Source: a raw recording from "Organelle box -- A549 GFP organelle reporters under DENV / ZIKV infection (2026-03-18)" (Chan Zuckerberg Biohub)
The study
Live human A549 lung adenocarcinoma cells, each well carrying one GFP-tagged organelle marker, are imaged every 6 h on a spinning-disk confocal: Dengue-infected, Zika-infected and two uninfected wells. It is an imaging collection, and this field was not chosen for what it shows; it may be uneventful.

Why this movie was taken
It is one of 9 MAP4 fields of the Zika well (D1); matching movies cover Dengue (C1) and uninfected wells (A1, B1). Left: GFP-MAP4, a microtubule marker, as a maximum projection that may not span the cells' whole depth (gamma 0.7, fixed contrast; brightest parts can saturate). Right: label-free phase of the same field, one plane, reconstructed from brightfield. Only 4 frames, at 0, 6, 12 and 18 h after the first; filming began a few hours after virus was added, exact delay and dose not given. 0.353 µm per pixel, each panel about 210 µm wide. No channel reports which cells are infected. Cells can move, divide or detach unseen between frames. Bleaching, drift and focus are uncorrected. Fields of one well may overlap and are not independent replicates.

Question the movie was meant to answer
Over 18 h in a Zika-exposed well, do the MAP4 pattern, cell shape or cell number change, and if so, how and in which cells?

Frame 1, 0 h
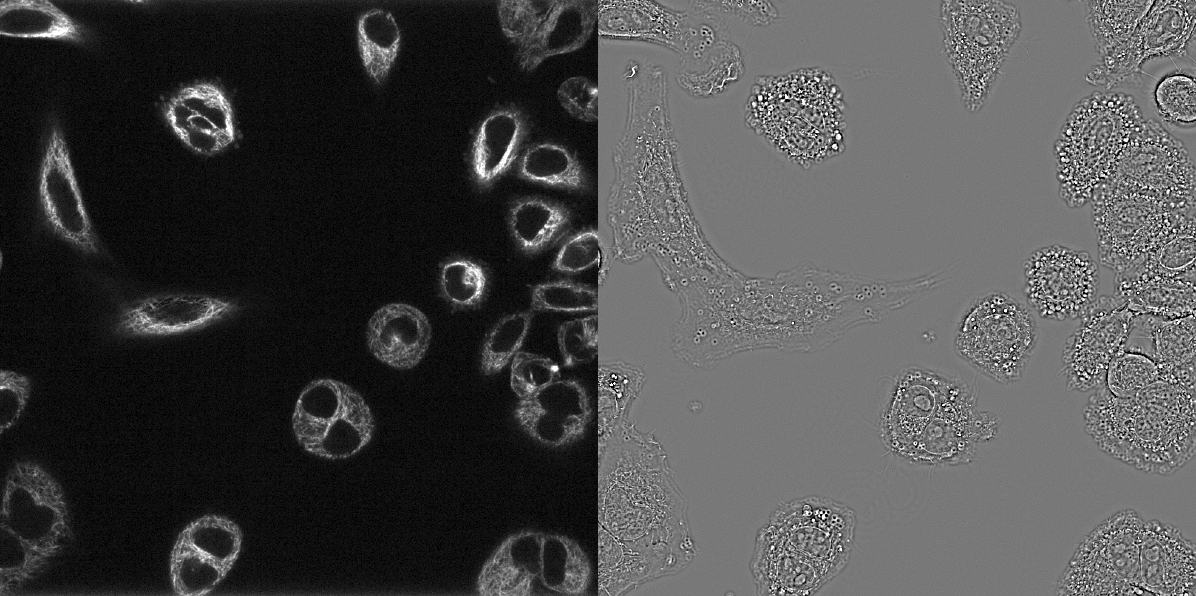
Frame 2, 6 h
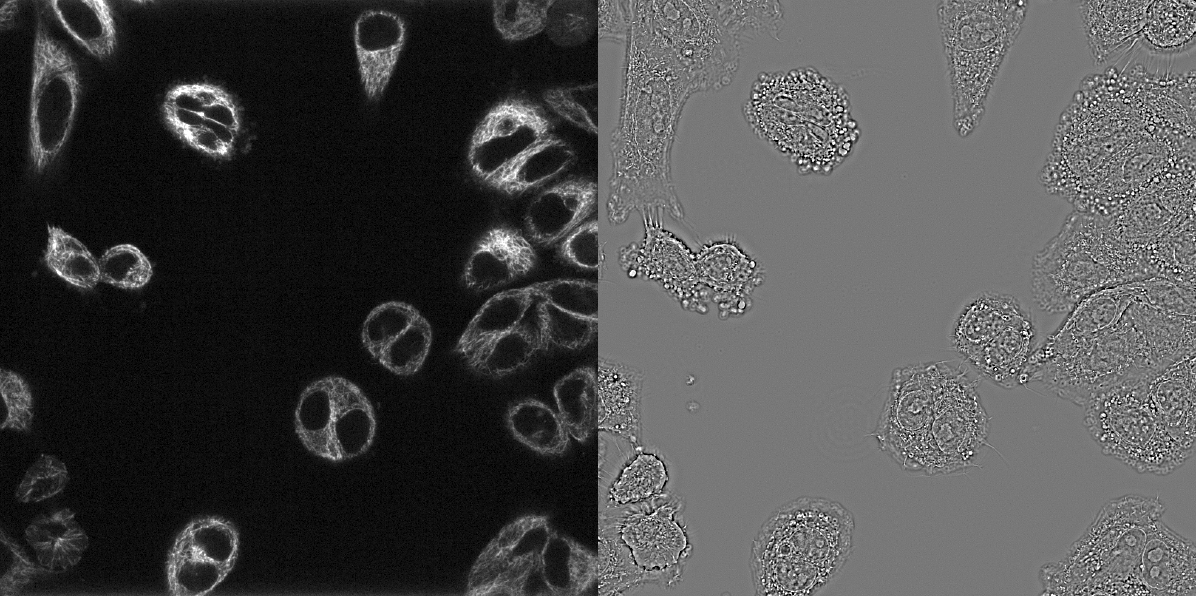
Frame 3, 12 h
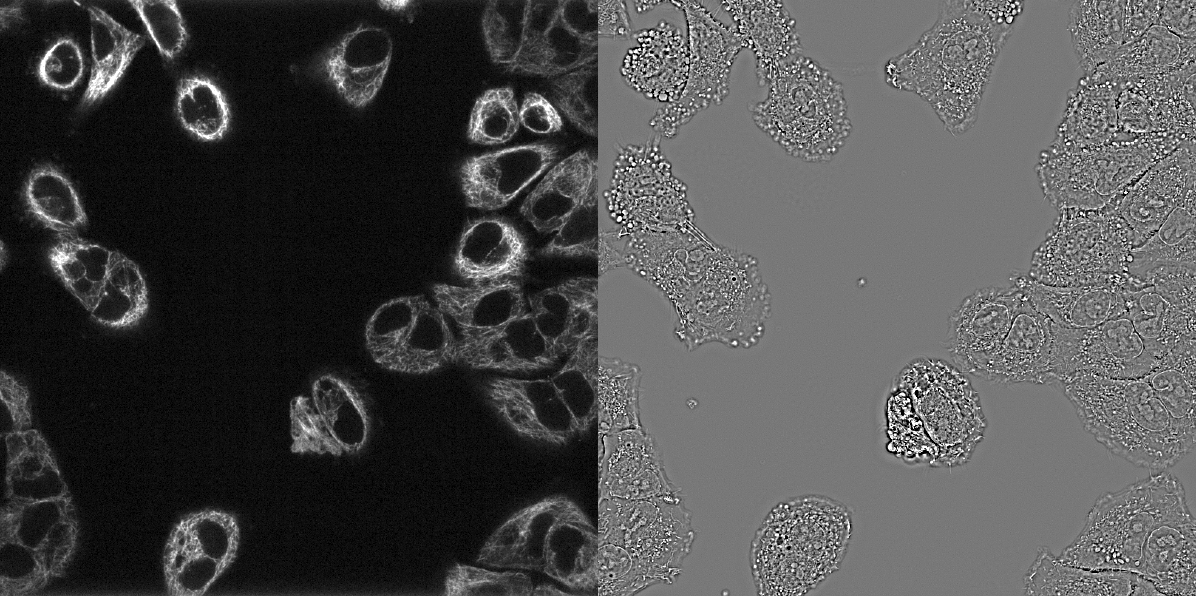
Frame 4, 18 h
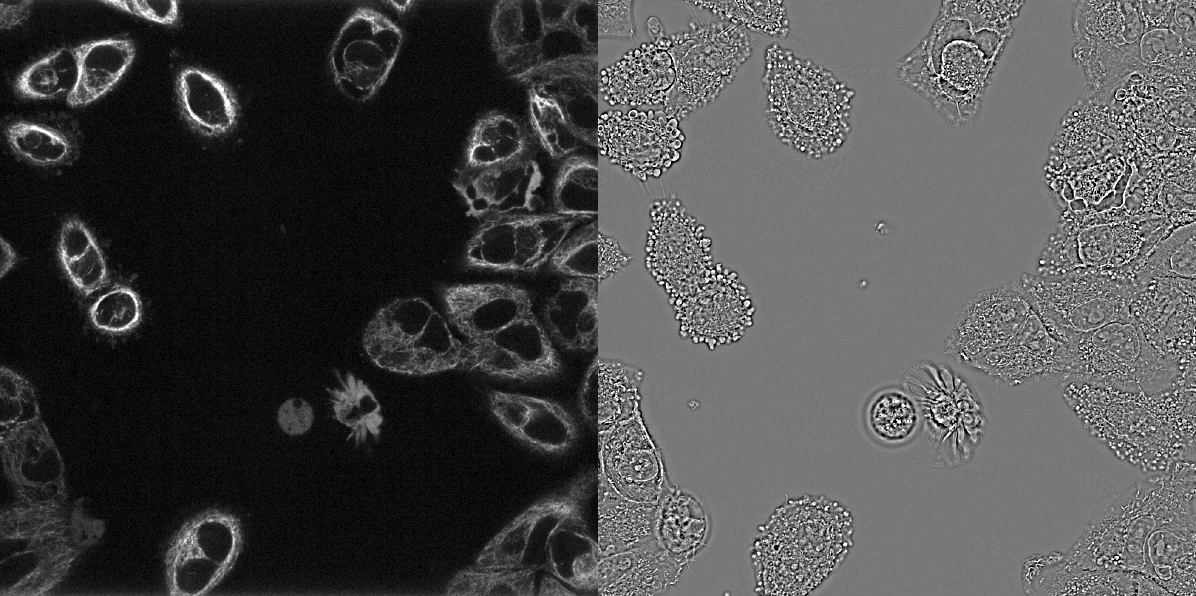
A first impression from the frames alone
MAP4 rings enclose more than one kind of compartment, with partitions, curls or nested rims inside. The rings are not all simple outlines of a nucleus. At 12 h one edge cell has a curled MAP4 structure inside its ring, and another ringed cell has a dark zone beside a hazier one crossed by faint filaments. At 18 h one of the pair has two zones split by a MAP4 partition, the other has short bent filaments inside its ring, and edge cells show rounded subcompartments. A nucleus caged together with a juxtanuclear replication compartment would look like this, as described in other work on infected A549 cells. Lobed nuclei, small vacuoles, or filaments above the nucleus added by the projection could also explain it.

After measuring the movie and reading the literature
Some Zika-well microtubule rings hold two compartments
In lung cells from one Zika-exposed well, 15 of 51 cells scored at 12-18 h (1 of 39 uninfected) had a microtubule ring enclosing two compartments, which resembles the published microtubule cage around the nucleus and the Zika replication site, although nothing here marks virus or DNA.

No channel shows virus, DNA or ER, there are no z-slices, and there is one Zika well. Infection and cause are therefore untested. What follows separates what is seen from what is inferred.

Seen: the first reader's examples are real. At 12 and 18 h some MAP4 rings hold a curl, a partition, bent filaments or rounded subcompartments. At 18 h hazy zones carry about three times the MAP4 signal of the dark zones beside them, with negligible saturation. Some rings are simple, and the pattern also occurs at the dense island.

How common: after merging repeated cells, strict two-zone rings were found in 15 of 51 Zika-well cells, 1 of 39 uninfected and 1 of 26 Dengue-well cells. At 0-6 h crops gave 5 of 48, 0 of 30 and 0 of 12. One Zika movie overlaps the main field, so the repeat rests on one separate area of the same well. I had seen the movies before scoring. Looser scoring is less specific: kidney-shaped nuclei with hazy zones were 5 of 30 in uninfected crops at 0-6 h. An automatic measure of microtubule-poor interior rose in the Zika movies, but one of five settings was flat for the main movie and another rose slightly in one uninfected and the Dengue movie.

What the zones are: among the 15 Zika cells, phase shows a nucleus beside a separate grainy zone in 3, halos or clear spaces in 3, one oval spanning both zones in 2, and is unreadable in 7. The projection could thus have produced some examples by laying filaments over a nucleus, and this is the best reading for the bent filaments in the compact pair. It does not by itself explain the rarity in uninfected cells, which were projected the same way. One cell can be followed from a simple nucleus to a zone beside it and then to a rimmed ball.

Best explanation, inferred, about 60%: a replication compartment beside the nucleus, enclosed with it by a microtubule cage. Stress or rounding, overlying filaments, lobed nuclei and vacuoles remain, and an uninfected, apparently newly divided cell shows the curl.

Nearest known: PMC13288479, opened, states that in Zika-infected A549 cells a microtubule cage surrounds the nucleus and the clustered replication vesicles. PMC8699624 adds a microtubule core, a bean-shaped nucleus and slower dengue. The source record has no paper and does not mention this. What is left as new is the live MAP4 view and, weakly, the nested late ball.

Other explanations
1. Filaments above or below one nucleus, merged by the projection: 2 of 15 cells have one phase oval spanning the zones and 7 of 15 are unreadable. Best reading for the bent filaments in the lower pair member. Against as a general cause: the same projection gives 1/39 in uninfected cells, and single-plane phase separates the zones in 3 of 15. About 15%; cannot be excluded without z-slices.
2. Rounding, division, stress or death, with or without infection: an uninfected small cell near a midbody-like bridge has the curl (crop 118), and one 0 h Zika example also adjoins such a bright body (crop 75). Zika cells are more often rounded and blebbing; no rounding-matched count was made. About 12%.
3. Lobed or multiple nuclei, or neighbouring cells: common everywhere, excluded from the strict score as far as could be judged; crop 56 is uncertain. About 8%.
4. Vacuoles, cell shrinkage or cell-in-cell: 3 of 15 cells with halos or clear spaces and the tracked 18 h cell. Its zone arises beside its own nucleus at 12 h with no neighbour seen entering, but 6 h gaps remain. About 5% overall, about 40% for the late halo cells.
5. Well or density difference: one Zika well; its fields are sparser. Not separable here from infection. Uninfected fields also contain isolated cells at the island edge, but they were not counted separately.

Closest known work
Nearest: PMC13288479 (opened). Same cells, A549: its introduction says Zika replication vesicles cluster at the MTOC 'with the asymmetric VRVs and the nucleus surrounded by an MT cage', and its results give cages in about 80% of control-siRNA Zika-infected cells at 24 hpi. Differs: fixed, stained, infected cells identified; here live GFP-MAP4 with no infection label.
PMC8699624 (opened): SNB19 cells; viroplasm beside a bean-shaped nucleus, often toroidal with a microtubule core and cage; dengue mature at 48 h. A core would explain curls, and slow dengue fits 1/26 cells here. Differs: other cell line, fixed staining plus short EB3 live imaging.
PMC13517270 (opened): NS3 alone makes a similar microtubule-caged structure in fixed SNB-19 cells.
PMC10754076 (not opened, abstract only): live imaging of perinuclear main replication compartments by ER.
What is left as new: a 6-hourly live MAP4 view, and possibly the late nested ball. The 2017 report on Zika replication factories is recalled from memory and was not returned by search.

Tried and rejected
Saturation artefact: rejected. Restriction to the sparse side: rejected. Treating the three Zika movies as separate fields: rejected after the overlap test. Crops that missed a cell were excluded by eye: 12 of 144 late, 6 of 96 early. Fisher tests (p 9e-5 on crops; a check: p 7e-4 on merged cells) are descriptive only, since one well carries each virus. Merging was by position (25 px), so fast-moving cells may still count twice; 40 px gives 15/47, 1/37, 1/26. A check boxes on the tracked cell at frame 2 were misplaced and are not used; a check panel 10 missed its cell. First script failed on a missing module.

